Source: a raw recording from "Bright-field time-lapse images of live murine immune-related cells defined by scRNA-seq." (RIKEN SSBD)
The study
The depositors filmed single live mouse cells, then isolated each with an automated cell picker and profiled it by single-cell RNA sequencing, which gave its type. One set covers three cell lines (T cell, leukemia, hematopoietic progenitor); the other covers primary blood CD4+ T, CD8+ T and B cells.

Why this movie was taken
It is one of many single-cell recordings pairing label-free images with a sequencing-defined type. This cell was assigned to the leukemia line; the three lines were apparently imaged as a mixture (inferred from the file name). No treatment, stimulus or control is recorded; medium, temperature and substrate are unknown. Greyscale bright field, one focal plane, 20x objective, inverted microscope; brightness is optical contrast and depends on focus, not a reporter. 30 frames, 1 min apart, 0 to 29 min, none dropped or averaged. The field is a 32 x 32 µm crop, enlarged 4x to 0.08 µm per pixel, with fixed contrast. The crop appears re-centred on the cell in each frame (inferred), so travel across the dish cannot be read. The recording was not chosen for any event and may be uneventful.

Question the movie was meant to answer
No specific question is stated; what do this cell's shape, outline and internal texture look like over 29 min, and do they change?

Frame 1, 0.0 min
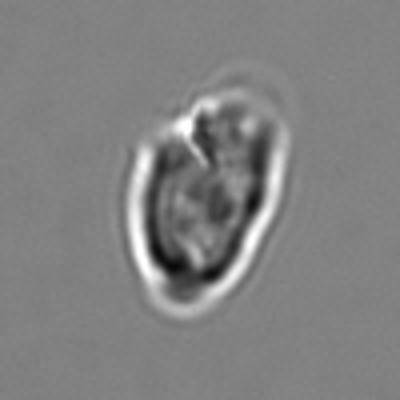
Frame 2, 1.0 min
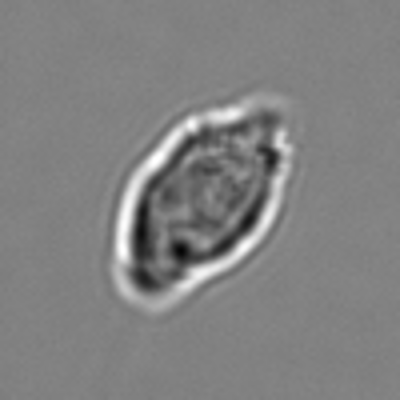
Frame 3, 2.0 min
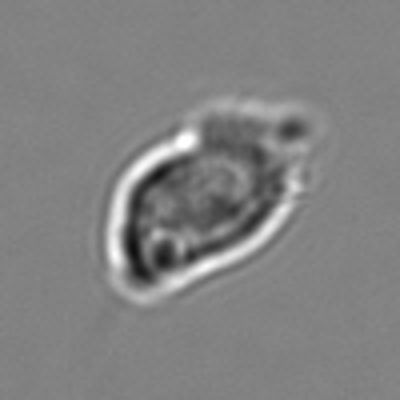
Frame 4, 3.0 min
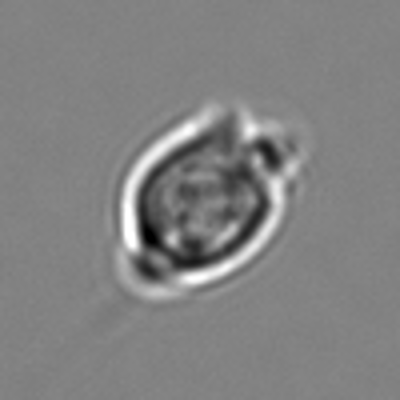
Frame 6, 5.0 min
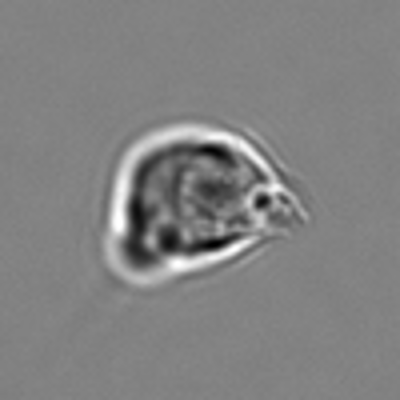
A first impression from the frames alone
The protrusion site seems to sweep repeatedly the same way around the margin, then reverses its sense once the cap is lost. Seen: successive protrusions do not appear at random opposite the cap. The active site goes clockwise, as viewed, from the end opposite the cap onto one flank at 3-5 min (ragged edge to pointed flap), 6-8 min (lobe, corner, side knob), 11-13 min (creased fold, wide apron, strutted apron) and 14-17 min (tapered lobe, ragged edge, creased corner, side lobe). Between sweeps it jumps back to its start, giving restarts roughly every 3-5 min. After the cap is drawn in, the site moves the other way from 20 to 24 min (lobe, veil, finger, fan, forked finger). Inference: an actin or contractility wave may travel along the cortex, with the cap acting as a barrier that resets it. Established: cortical actin waves occur in other leukocytes and in amoebae. Caveats: 1 min sampling can alias fast motion, several frames have two active sites, and I chose the sweeps by eye.

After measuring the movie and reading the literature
Cell front wavers, then turns as tail retracts
In one leukemia cell the protruding front wavered opposite its tail with no reliable turning sense, then swung one way through about 160 degrees in six minutes as the tail was drawn in.

The tests that would settle this, seconds-scale imaging with an actin reporter in many cells with and without tails, cannot be run here, and the repeat test came out against: 0 of 4 testable companion movies show one-way travel. What follows is one cell.

It keeps a rounded cap, probably a uropod, at lower left for about 18 minutes while its opposite side throws out flaps, lobes and spikes. The first reader saw these move clockwise in repeated sweeps, restart, then move the other way once the cap was gone, and suggested a cortical wave reset by the cap.

The protrusion site was measured four ways, including scoring of frames shuffled, rotated and mirrored. Three of the four named sweeps are monotonic. But over 0-18 min, 53-60% of steps are clockwise, no different from shuffled order (p 0.09-0.30), steps are not small, and there is no significant autocorrelation. In favour of the sweep, the hand-scored series has a saw-tooth skew (p 0.01-0.02) and a longest clockwise run at p 0.02; automated measures do not share these. In 7 of 19 frames two sites compete, and the choice moves the clockwise fraction from 0.41 to 0.62. An artificial saw-tooth with up to 15° jitter is detected, but not dependably at 25°. A clean wave is excluded; a noisy one is not.

What stands is one later turn. From 18 to 24 min the site goes counter-clockwise through 156-173°, about 26° per minute, in 6 of 6 steps by scoring and softness and 5 of 6 by outline; p 0.021, 0.002 and 0.095. The dark pole deep to the outline stays opposite the front and turns with it (resultant 0.97-0.98), though that link fades in the cell centre. The simplest reading is that the front-rear axis turns; passive rolling is not excluded. After 24 min the site jumps about.

The turn coincides with the drawing-in of the cap, but two measures already drift that way from 15 min, so cause is untested. The one other cell whose tail is absorbed swings its tail through defocus and gives no clean test.

Re-centring cannot rotate a frame, but one-minute sampling can alias travel, and a single focal plane can hide a protrusion. The record says nothing on this. Rotation of pseudopod sites at 36-45° per minute is published for Dictyostelium, along with ordered pseudopod splitting, shape waves and ruffle waves in microglia. The finding is ordinary.

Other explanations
1. Repeated one-way lateral actin or contractility wave, reset by the cap (first reader). For: three monotonic stretches; blinded skew p 0.01-0.02; 5 of 6 clockwise steps at 11-17 min. Against: automated measures null, steps not small, 3-4 points per sweep, dependence on site choice in 7 of 19 frames, 0 of 4 repeats. The inner pole also swings with the protrusion in the cap period, which favours a body swing. About 10%.
2. Rotation or oscillation shape modes as in Dictyostelium. For: about 26°/min is near the published 36-45°/min. Against: a single half turn, then jumps. As a description of 18-24 min about 30%; it overlaps the best explanation.
3. Alternating left/right pseudopod splitting sampled once a minute. For: known order in amoebae, giving equal turning senses. Against: negative lag-1 correlation small and not significant (-0.2 to 0). About 20%.
4. Aliasing: 1-min sampling cannot tell travel from replacement. Not excluded for any interval, including the later turn.
5. Passive rolling of a weakly attached cell at 20-24 min. For: the granules turn with the front. Against: protrusions of new form at each step. About 15%; not separable here.

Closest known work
PMC2581918 (opened): nearest. Spontaneous Dictyostelium shape falls into elongation, rotation (lateral propagation of pseudopodia, 36-45°/min, lasting 10-20 min) and oscillation (period 2.5-3.5 min) patterns. Same: one-way travel at a similar rate at 18-24 min, minute-scale re-extension. Differs: amoeba, fast sampling, many cells. Left as new: only one example in a mouse leukemia cell, coinciding with tail retraction.
PMC2668753 (opened): pseudopods split at about 55-60°, alternating left/right about 3:1; de novo ones nearly random. Differs: alternation rather than one-way steps.
PMC3305346 (opened): shape waves run from front to back on alternating sides; it cites neutrophil actin waves extinguished at obstacles. Differs: seconds scale, obstacles outside the cell.
PMC6705860 (opened): lateral ruffle waves set the turn direction in microglia. Same: an immune cell. Differs: actin waves tracked.
PMC8595366 (opened): a strong myosin II rear resists reorientation in HL60 cells; weakly polarised cells reorient. Differs: optogenetic input in channels.
PMC10553818 (abstract only): local negative feedback on Rac at the HL-60 front lets cells reorient.

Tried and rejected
Edge-growth maximum: noisy at 1 min; kept only as a fourth measure. Dark pole within 0.72 radius: biased by the dark rim; replaced by fixed depth below the outline. Unrestricted softness run (10 steps, p 0.004): includes jumps above 65° after 24 min; replaced by a step-limited run. Blind scoring was done by someone who knew the claim and could recognise frames; mirroring hides the sense only in part. No correction for several measures and windows; the 18-24 min window was chosen after seeing the series, though the shuffle test searched the whole movie. Raw data: re-centring shifts the frame but does not rotate it, so it cannot make a turn, though it hides dish travel; a single focal plane can make a protrusion look soft or vanish and may shift the scored site; 1-min excerpting can alias any direction; frames are not averaged or projected. Tests needed but not possible here: seconds-scale imaging, an actin reporter, many cells with and without tail loss.

